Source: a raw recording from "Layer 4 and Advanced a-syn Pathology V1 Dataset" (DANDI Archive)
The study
Alpha-synuclein preformed fibrils, which seed Lewy-like aggregates, were injected into mouse primary visual cortex (V1), and neuronal calcium was imaged there in vivo months later. The collection follows activity in layer 4 (Scnn1a-Cre:GCaMP8s mice, 3-6 months after injection) and at advanced pathology (Thy1-jRGECO1a mice).

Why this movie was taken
It is one of many runs, not chosen for what it shows. It is a visual stimulation run labelled DG (read as drifting gratings) in a live mouse 5 months after injection; whether it received fibrils or was a control is not stated. Stimulus times are not stored. Two-photon imaging of GCaMP8s, mainly in layer 4 excitatory neurons, brightens when they fire and does not label aggregates. Left: fluorescence, fixed contrast. Right: same field, dF/F against each pixel's 30th percentile, 0% (black) to +84% (white); fine speckle is noise and embossed edges are tissue motion. The clip covers 0-59.6 s in 150 frames, about 0.4 s apart, each averaging 4 raw frames (10 Hz), so faster events are blurred. It is an excerpt (raw frames 251-850 of 1500), rigidly aligned and smoothed. Scale not recorded; view may be rotated or mirrored.

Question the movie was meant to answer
Which cells, if any, change in calcium signal during the visual stimulation run, when and where in the field, and are any changes shared between cells?

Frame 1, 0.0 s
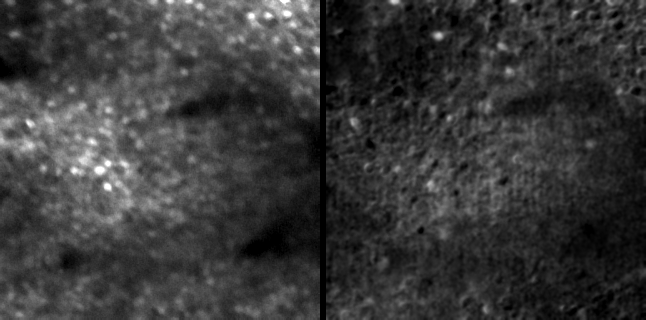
This field is layer 4 of a living mouse's visual cortex, where Scnn1a-expressing excitatory neurons receive thalamic input and excite one another and the layers above. Spikes open voltage-gated calcium channels, and the calcium that enters binds GCaMP8s, so each cell's brightness tracks its recent firing. The small bright spots are probably cell bodies, set in a diffuse glow of intermingled dendrites and axons (neuropil). Elongated dark bands are probably blood vessels, or their shadows, which contain no indicator. The brightest somata cluster in one patch and along one edge of the field, but steady brightness also depends on expression, depth and resting calcium, so it does not identify the active cells.

Drifting gratings normally drive V1 neurons according to their orientation and direction preference, so a response may involve scattered cells or a shared rise in neuropil. Synuclein aggregates could disturb that balance, but this animal's treatment is unknown and aggregates are unlabelled.

At this moment activity looks sparse. A few isolated soma-sized spots stand above their own baseline, and neuropil around the central patch is weakly raised, without widespread cellular firing. Paired light and dark rims on many cells reflect tissue displacement, so they are not evidence of calcium change. Whether a grating is on is unknown.

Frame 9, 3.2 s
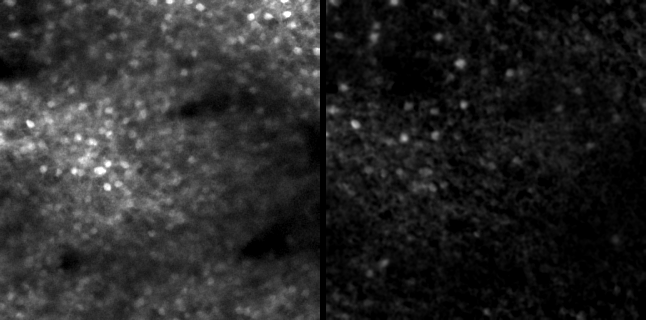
A shared rise in calcium gives way to staggered firing in a small subset of layer 4 neurons, and a smaller shared rise follows before the tissue quietens. At 0.4 s the neuropil brightens broadly through the central patch and beyond it, while one soma at the patch's outer margin rises sharply. By 1.2 s the neuropil is falling, but a loose group of somata in and above the patch has switched on. These cells do not keep step: one fades by 2.0 s as its neighbour strengthens, and another cell in the darker tissue above brightens only then. At 2.0-2.4 s neuropil climbs again, from about 14% to 21% above baseline, against 26% at 0.4 s. By 3.2 s it is near baseline and the remaining cells are dimmer.

Because the neuropil here is mostly layer 4 dendrites and axons, these rises probably reflect common input or recurrent activity, which only some cells turned into strong firing. Somatic signals lasting over a second suggest repeated spikes plus indicator decay. A grating response would fit, but so would an arousal change. The dark vessel-like bands, which hold no indicator, brighten by a similar fraction, so out-of-focus light or a brightness change also contributes.

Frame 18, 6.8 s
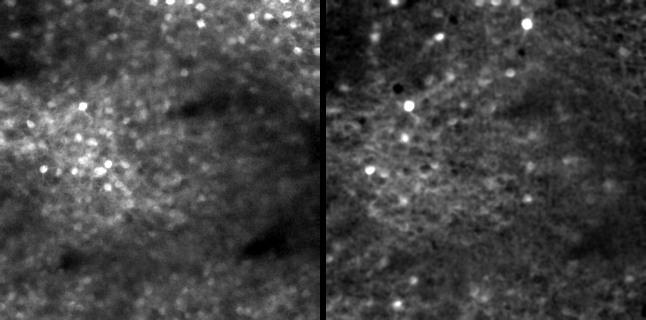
A second wave of shared activity builds in layer 4 at the end of this interval, after a few neurons have fired with little neuropil. By 3.6 s a soma on the patch's upper margin and another just inside the patch are both intense, with weaker somata around them. The patch cell fades by 4.8 s. The upper-margin neuron, with a thin process beside it that is possibly its dendrite, stays strong through 6.0 s and dips only briefly at 6.4 s. That is too long for one short burst and suggests sustained or repeated spiking.

The neuropil is lowest at 5.6 s and already climbing by 6.0-6.4 s, when a distant soma near the bright edge cluster lights up. At 6.8 s the upper-margin neuron is at full strength again, a soma on the patch's far side brightens sharply, and the neuropil rises across the whole field. Separated cells joining a broad rise again point to common input, visual or arousal-related. Tissue motion is evident at 4.4-6.4 s, but the strong round somata are too bright and localised for it to explain. Some somata stay dark within the raised neuropil, so recruitment remains selective.

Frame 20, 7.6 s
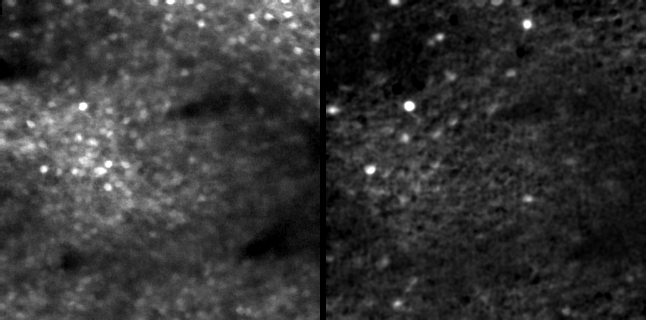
The shared rise falls back within 0.4 s but does not vanish, while a few layer 4 neurons keep high calcium, so population input and the output of individual cells begin to separate again. The neuropil drops from about 28% to 19% above baseline by 7.2 s and eases to 17% at 7.6 s, still raised over most of the field. The upper-margin neuron and the soma on the patch's far side stay bright throughout. They probably kept spiking as the common drive weakened, though a large calcium load that is slow to clear would look similar, and both are at the display ceiling, which would hide a decline.

Other recruited cells fall away: a soma inside the patch fades, and the distant one near the bright edge cluster starts to shrink and dim. One soma at the field's margin brightens over 7.2-7.6 s, against the falling neuropil, so firing is again staggered. The thin process stays lit beside the upper-margin neuron, which strengthens the case that it is that cell's dendrite.

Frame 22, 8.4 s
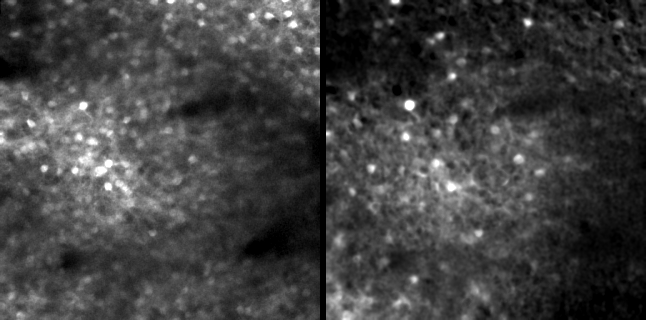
A third shared wave rises in layer 4 within about 0.4 s, and it recruits a partly different set of neurons. It starts from neuropil that has not returned to baseline: the field is about 20% raised at 8.0 s. By 8.4 s the rise is concentrated in the central patch and the tissue below, while the far side of the field falls slightly. That uneven territory favours local layer 4 activity over a uniform brightness change. Two somata inside the patch switch on strongly, joined by several weaker ones beside and below it. Another patch cell had already been strengthening, so recruitment is not fully synchronous.

The far-side soma recruited by the last wave has lost more than half its rise and does not rebound, although neuropil around it rises. The upper-margin neuron stays bright through both waves. Changing membership under a common drive would fit a new grating orientation or direction, but also spontaneous recurrent activity. Movement-like edges at 8.4 s suggest tissue displacement may exaggerate the neuropil rise, but probably not the strongest new somata.

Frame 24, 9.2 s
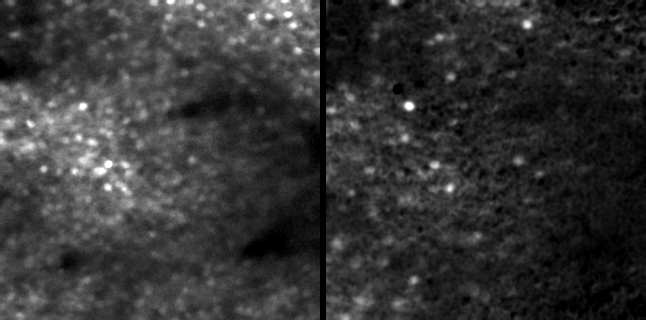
The third wave subsides more slowly than it rose, and over the first 0.8 s it shrinks without ending. By 8.8 s the diffuse signal is weaker but still strongest in the central patch and below it, where the two strongly recruited neurons stay bright. By 9.2 s the neuropil has fallen to about 17% above baseline, with much of its excess in the patch gone. Both somata are dimmer but still clear, while weaker cells beside and below them have mostly faded.

No new soma switches on strongly, though a small one between the two leaders flashes at 8.8 s. This looks like common drive weakening, with somatic calcium, indicator decay and perhaps some continued spiking outlasting it. The upper-margin neuron remains very bright, but the process beside it has dimmed, so its firing may be easing behind a saturated soma.

The fall is concentrated where the rise was, while the far side of the field hardly changes. That fits a local loss of activity in and below the patch better than a uniform brightness change.

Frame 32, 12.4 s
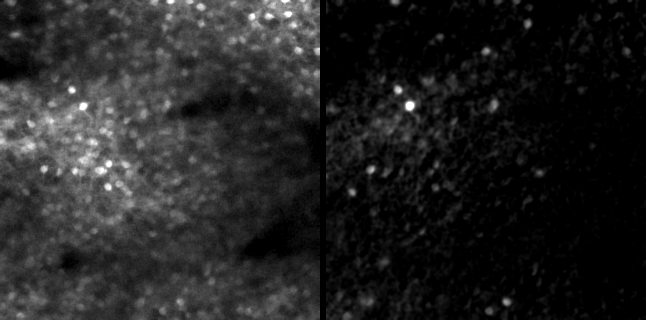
After the third wave, layer 4 firing is dominated by two neighbouring neurons that trade strength while both stay active. The neuropil falls to about 4% by 10.0 s, and the two patch somata decay to weak signals by 10.4-10.8 s. A neuron just beyond the upper-margin cell, on the side away from the patch, was well below its own baseline at 9.2 s, yet is intensely bright by 10.0 s. That dark start suggests it is active often enough to raise its 30th-percentile baseline.

The upper-margin neuron dims gradually to a low at 11.2 s, supporting the earlier hint that its firing was easing. By 12.0 s the pair reverse: it strengthens again while its neighbour eases. Both stay far above their quiet levels, so this is overlapping activity with shifting balance. Different stimulus preferences would fit, but so would independent bursts, and one exchange does not show inhibition.

Also by 12.0 s, two somata on the patch's outer side, a pair near the far margin and a cell beside the dark band brighten. Neuropil rises across the field to about 16% at 11.6 s, the dark vessel-like bands rise with it, and both fall by 12.4 s while these somata persist, so the field-wide part may not be neuronal.

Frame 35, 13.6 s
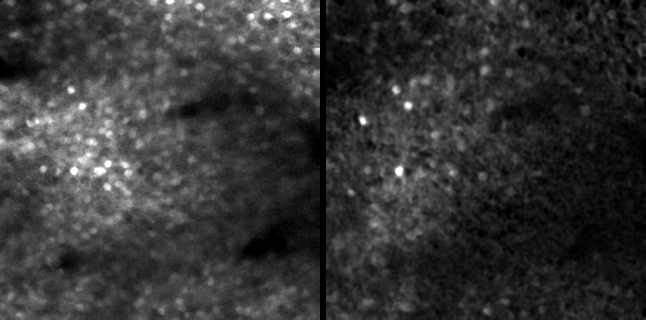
A fourth shared rise builds in layer 4, and this time two newly active neurons visibly lead it. At 12.8 s the neuropil empties and the cells recruited earlier dim, consistent with their firing easing. By 13.2 s a soma inside the patch and another on its outer side switch on while the neuropil has only begun to rise. Both are intense by 13.6 s, when the diffuse signal is higher across the patch, the tissue below and, more weakly, much of the field. These two cells may have responded earlier or more strongly to the same input; their lead does not show that they drive the wave.

Thin processes extend above and below the patch soma as it brightens, probably its dendrites filling with calcium as action potentials spread back into them. The upper-margin neuron eases slightly, while its neighbour recovers a little. Embossed edges in the bright edge cluster at 13.6 s mark motion, so a focal shift may inflate the distant rise, but not the two compact somata.

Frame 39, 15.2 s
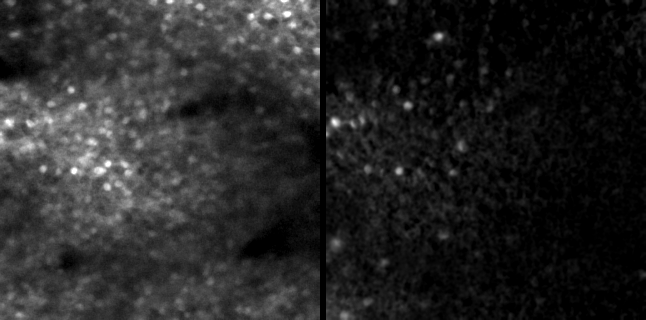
The fourth shared rise lingers for more than a second and then ends, and layer 4 firing passes to new neurons away from the patch centre. At 14.0 s the neuropil has begun to fall in the patch, but the field as a whole stays about 15-18% raised through 14.8 s, so the diffuse signal spreads out before it drops at 15.2 s. Another patch soma peaks at 14.0 s and fades by 14.4 s. The two leading cells part ways: the one on the patch's outer side dims steadily and is weak by 14.8 s, while the patch cell weakens but is still clear at 15.2 s. Its dip at 14.4 s coincides with strong tissue motion, so renewed firing there is uncertain.

By 14.8 s three other somata brighten: one at the patch's far outer edge, one in the dark tissue above and a weaker one below the patch. All persist at 15.2 s, when motion has eased and neuropil is near baseline almost everywhere, so they look like genuine calcium rises. Their late onset probably reflects different tuning or local recurrent input rather than the drive behind the wave. The upper-margin neuron and its neighbour both decline.

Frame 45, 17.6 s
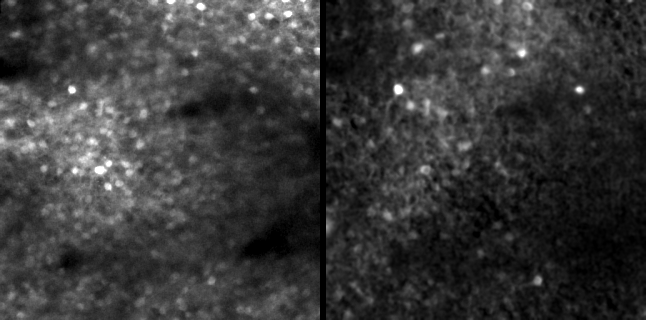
A fifth shared rise builds in layer 4, again after individual neurons have begun firing, and it now extends from the patch toward the bright edge cluster more than into the tissue below. First, activity passes between separate cells: in the dark tissue above, one soma fades as its neighbour switches on by 16.0 s. At 16.4 s a patch soma flashes and is nearly gone by 17.2 s, consistent with a brief burst, while another cell above the patch lights up and persists.

At 16.8 s the upper-margin neuron's neighbour and two distant somata begin to rise with neuropil still near baseline. All three are intense by 17.2-17.6 s as the diffuse signal climbs, and a cell far below joins last. The upper-margin neuron itself does not join and stays at its reduced level. This repeated lead suggests some cells respond early or strongly to common input. By 17.6 s the upper tissue is about 30% raised and the far side only about 11%. That uneven territory favours local activity and could reflect a different stimulus or input pattern. Tissue displacement may contribute, since edges near the cluster show motion.

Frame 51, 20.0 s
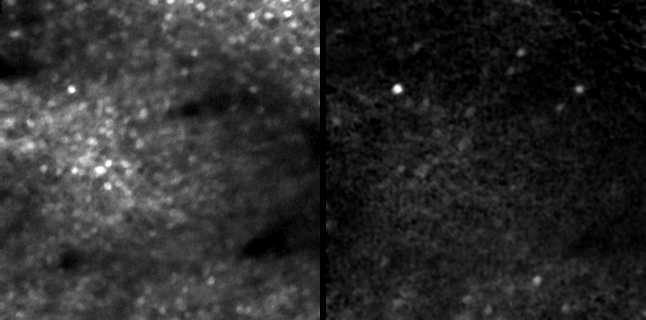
The fifth shared rise peaks by 18.0 s and then ends unevenly across layer 4, while its recruited neurons fire on for another second or more. By 18.4 s the neuropil has dropped toward the bright edge cluster but stays raised in the lower patch, around a soma that became intense at 18.0 s, so the territory of shared input or recurrent activity shifts. Much of the field is still about 18% raised at 19.2 s and fades only over the last second.

New cells join as the wave falls: one beside the far distant soma, and two at the field margin near the cell far below, all clear by 18.8-19.2 s. The upper-margin neuron's neighbour and the two distant somata stay bright for about two seconds or longer. In mouse V1, jGCaMP8s signals usually fall by half well within a second of a grating ending (PMC10060165), so sustained spiking is likely, perhaps to one lasting stimulus.

By 20.0 s the distant and lower cells have dimmed together and neuropil is low, leaving the upper-margin neuron's neighbour dominant. Near the edge cluster, tissue falls to baseline amid motion, so displacement or a brightness shift may deepen this final dimming.

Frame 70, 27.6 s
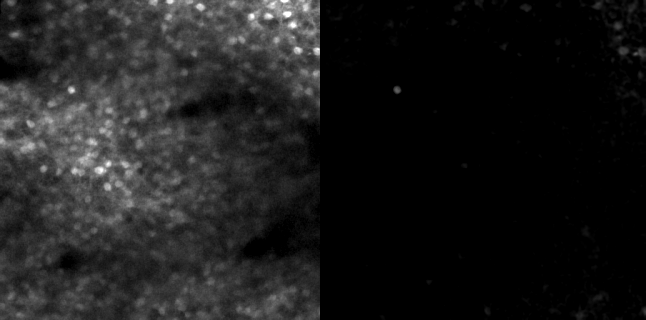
Layer 4 moves from repeated shared waves into a quieter state, interrupted by one field-wide lift and sparse, staggered firing. The neuropil is at baseline by 20.4-21.2 s while the upper-margin neuron's neighbour stays bright. At 22.0 s the whole field rises to about 19% above baseline and is gone by 22.8 s. Dark vessel-like bands rise at least as much, so this lift is probably partly brightness or out-of-focus signal. Scattered somata above and below the patch are active at 22.0-22.4 s. Most fade by 24.0 s, but a few lower cells persist longer.

At 25.2 s nearly all tissue sits below its own baseline. The earlier lows therefore probably still contained background activity. A blank or ineffective stimulus, or lower arousal, would fit, but a focal or brightness shift could also darken the whole field.

The quiet is not complete: at 26.4 s the same neighbour neuron, which had faded, fires again, with a patch soma and cells in the dark tissue above, where neuropil rises faintly. By 27.6 s this has collapsed, leaving mainly that neuron, dimmer.

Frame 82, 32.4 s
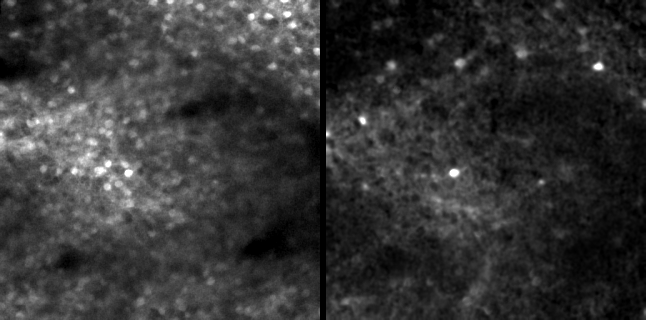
Layer 4 comes out of its quiet state in two steps: a weak diffuse rise, then a stronger shared wave that recruits two of the same neurons. The upper-margin neuron's neighbour has faded by 29.2 s, leaving little beyond motion streaks and speckle. At 30.0 s the diffuse signal rises faintly across the field, with one soma on the patch's outer side and one inside it. The dark vessel-like bands rise more than the tissue, so much of that lift is probably a brightness change or out-of-focus signal.

By 30.8 s activity narrows to the patch's upper side, where the neighbour neuron briefly returns and a cell above it brightens. That cell and one in the dark tissue remain clear at 31.6 s.

At 32.4 s neuropil climbs most in and below the patch, and more weakly toward the edge cluster. The two 30.0 s cells fire again, both intensely, alongside a bright soma near the cluster. Their joint return suggests shared input or tuning. The upper-margin neuron and its neighbour stay weak, and many somata remain dark holes in the glow, so recruitment is still selective.

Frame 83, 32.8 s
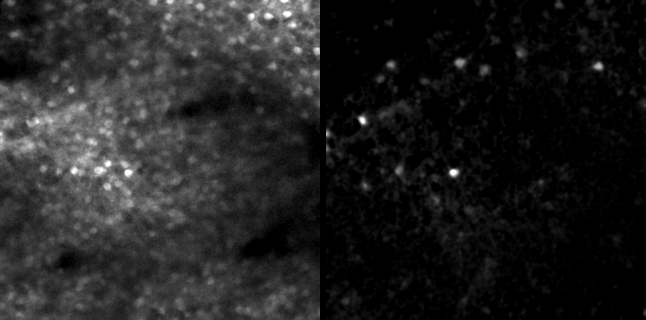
The diffuse glow drops within 0.4 s, leaving layer 4 activity visible mainly as a sparse set of somata. Neuropil falls to near baseline across the whole field, except for a faint strip on the patch's upper side, and most of the extra rise in and below the patch is lost. The patch cell and the outer-side cell that fired together stay intense, so their calcium outlasts the common signal, through continued spiking or slower clearance. The thin process beside the patch soma, probably a dendrite, is lost. Thin dendrites usually clear calcium faster than somata, which may also help explain why neuropil empties first.

The soma near the edge cluster dims, whereas two in the dark tissue above and one patch soma nearly hold their level and so stand out as the background falls. None of these clearly brightens, so the frame shows persistence, not new recruitment. The drop also reaches tissue with few active cells and the dark vessel-like bands, which suggests that a brightness or focal change supplies much of it. The end of the wave is therefore less certain than the persistence of its strongest cells.

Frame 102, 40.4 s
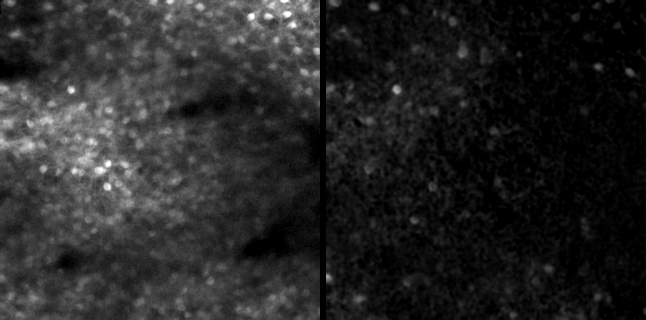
Layer 4 stays mostly sparse and staggered, with weak field-wide lifts and one local shared rise below the patch. The diffuse signal returns at 33.2-33.6 s, to about 12-14% above baseline, with the two paired cells still intense and another patch soma briefly joining them. The dark bands rise too, so part of that return is probably not neuronal. The pair then part ways: the patch soma is weak by 35.2 s, while the outer-side soma declines, recovers at 35.2 s and fades by 36.0 s. That recovery points to renewed spiking in the outer-side cell.

Other neurons take over separately. A soma by the edge cluster flares at 33.6-34.0 s, then one in the dark tissue and one on the patch's far side at 34.8-35.2 s, and margin cells at 37.2-38.8 s. The upper-margin neuron's neighbour returns by 35.6 s and holds a moderate signal through 40.4 s, probably from sustained moderate firing.

At 38.4-39.2 s neuropil in the tissue well below the patch rises to about 33%, against about 12% in the upper tissue, with a few somata lit inside it. This uneven territory fits local shared input, though the even, striped lift at 35.2 s is probably instrumental.

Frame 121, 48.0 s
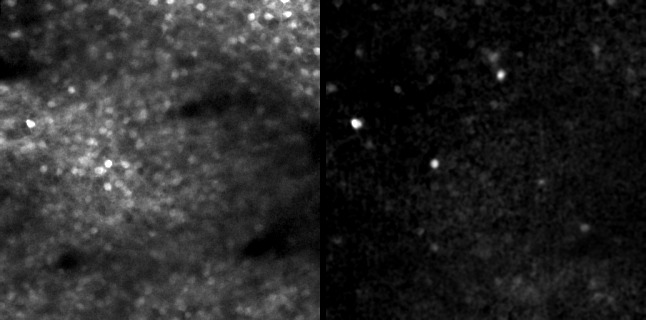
Layer 4 firing strengthens in a few widely separated neurons, and one clearly local shared rise appears near the bright edge cluster. At 40.8 s the field lifts to about 17% as the upper-margin neuron's neighbour peaks and cells at the field margins brighten; dark vessel-like bands lift as much. The neighbour neuron is weak by 44.0 s, then recovers at 45.6-46.8 s, which suggests separate bouts of spiking. A patch soma rises from 44.4 s, is intense by 45.2 s and stays bright to 48.0 s, so it probably fires repeatedly.

At 46.0 s tissue around the edge cluster rises to about 30% above baseline while the central patch is only about 9% raised. At least three somata there and in the dark tissue beside it brighten together, which fits shared input or recurrent firing confined to that territory. The diffuse signal is gone by 46.8 s, but the cell in the dark tissue fires on.

A patch-margin soma, near its own baseline until 47.2 s, is intense by 47.6 s with a thin process, probably a dendrite. It is the cell that fired at 0.4 s. Its onset follows the local wave, so it looks like a separate response. Staggered onsets fit selective tuning or independent bursts, with common drive only local.

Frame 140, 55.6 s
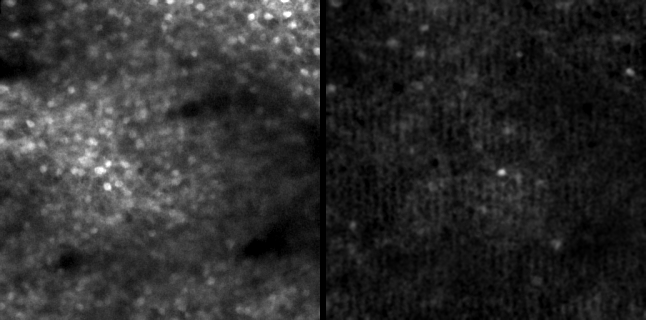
Layer 4 firing thins out further, as the three neurons active at 48.0 s wind down and only single cells replace them. All three dim together by 49.2 s and are weak by 50.4 s. A synchronous end to their firing is possible, but nearly the whole field drops below baseline too, so a focal or brightness shift may exaggerate the fall.

A soma at the edge of the patch facing the vessel-like bands, a different cell from the outer-side one of the 32.4 s wave, brightens weakly at 50.0-50.4 s. Then one in the lower patch fires strongly at 51.6 s, has already dimmed by 52.0 s and is weak by 53.2 s, consistent with a single burst. The vessel-side cell is lost in between but returns by 54.8 s and is clear at 55.6 s, so it probably fired in two separate bouts. The patch soma that was intense at 48.0 s is back at its baseline, a dark spot only against the raised field around it.

Several weak somata and neuropil rise in the upper tissue at 54.4 s, possibly sharing input, but motion streaks make this uncertain. The even, striped lift at 55.6 s is probably instrumental.

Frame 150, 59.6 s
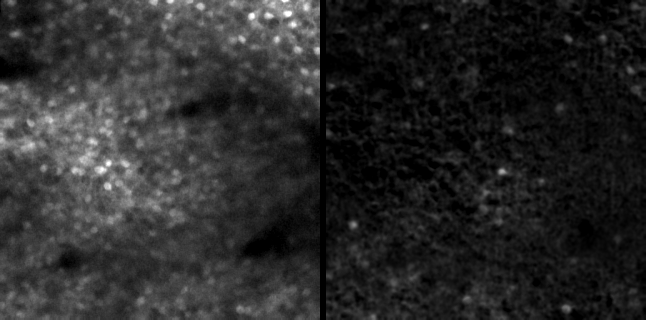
Layer 4 ends the clip in sparse, staggered firing, with one neuron holding a moderate signal while others come and go around it. The vessel-side cell stays above baseline from 55.6 to 59.6 s, too long for GCaMP8s decay after a single burst, so it probably keeps spiking. A soma between it and the dark band strengthens by 57.6 s, then weakens by 59.6 s. A close pair in the dark tissue above rises briefly at 56.8 s. A cell near the edge cluster switches on abruptly at 58.0 s, with neuropil around it rising more than in the patch, and fades over the next second. A soma below the patch is clear from 57.6 s onward.

At 58.4 s nearly the whole field falls below baseline and partly recovers within 0.4 s. A focal or brightness shift probably contributes, since a drop this even and brief is unlikely to be neuronal alone. Strong shared waves appeared early in the clip and at 32.4 s, with only local ones later, but without stimulus times neither these nor the scattered firing can be assigned to gratings.

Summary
Layer 4 excitatory neurons receive thalamic and recurrent input. Their spikes admit calcium, which GCaMP8s reports, while the neuropil glow mostly pools signal from dendrites and axons. Early on, the diffuse signal repeatedly rose together: broadly at 0.4, 6.8, 8.4, 13.6 and 17.6-18.0 s, with smaller lifts between. It fell over 0.4 to 2 s, often without reaching baseline. Each rise recruited only some cells, and several somata stayed bright afterwards. After about 20 s the field was lower and fewer cells were active. A further rise came at 32.4 s. Later shared activity was mostly local, below the patch at 38.8 s and near the bright edge cluster at 46.0 s, and firing ended sparse and staggered.

Part of the diffuse signal is probably not local calcium. Most field-wide swings are nearly uniform, and dark vessel-like bands change by a similar fraction. Uneven rises at 8.4, 17.6, 38.8 and 46.0 s are the better evidence for shared layer 4 activity.

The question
The movie answers this partly. It clearly shows that scattered neurons change their calcium signal: compact somata in and around the central patch at 8.4 s, others in the upper tissue and on the far side at 17.6 s, and a few isolated cells at 32.8 s. Some changes are shared: several somata and neuropil rise together at 8.4, 17.6 and 46.0 s, over different territories. Others are individual, as at 51.6 s and, weakly, 59.6 s. Motion, brightness changes or out-of-focus light may exaggerate the diffuse signal, but not readily the strongest somata. A spontaneous run from the same mouse also shows field-wide swings, somewhat smaller, so a grating is not needed to explain them. Without stimulus times, no change can be tied to a grating, and the movie cannot show any effect of fibrils.

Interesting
1. Two adjacent upper-margin neurons dominate at different times. One is strong from 3.6 to about 13 s while the other starts dark; they overlap from 10.0 s, and the second alone dominates at 17.2-22 s and returns at 26.4, 35.6-42 and 45.6 s. Mouse V1 mixes orientation preferences locally, with only weak clustering in layer 2/3 (PMC4974656), so different tuning is plausible. I am confident of the swap, but not of its cause. Aligning many repeats to grating direction would test it.

2. The diffuse signal averages about 14% above baseline in the first 20 s and about 3% in each later third, and active somata become fewer. Arousal, adaptation or changing stimuli could explain this; so could bleaching or brightness drift in part. The structure of the inactive tissue stays nearly constant, so a large focal shift is unlikely. I am moderately sure of the change, and unsure of its source. Pupil and running records, stimulus logs and a calcium-independent reference channel would help separate these.

3. A few somata brighten before neuropil peaks, notably at 13.2 s and 16.8 s. They may be more excitable or receive input earlier. My confidence is low, because frames average 0.4 s and only some waves show it. Faster imaging over many waves would test whether the same cells lead, and targeted optogenetic stimulation whether they can start a wave.

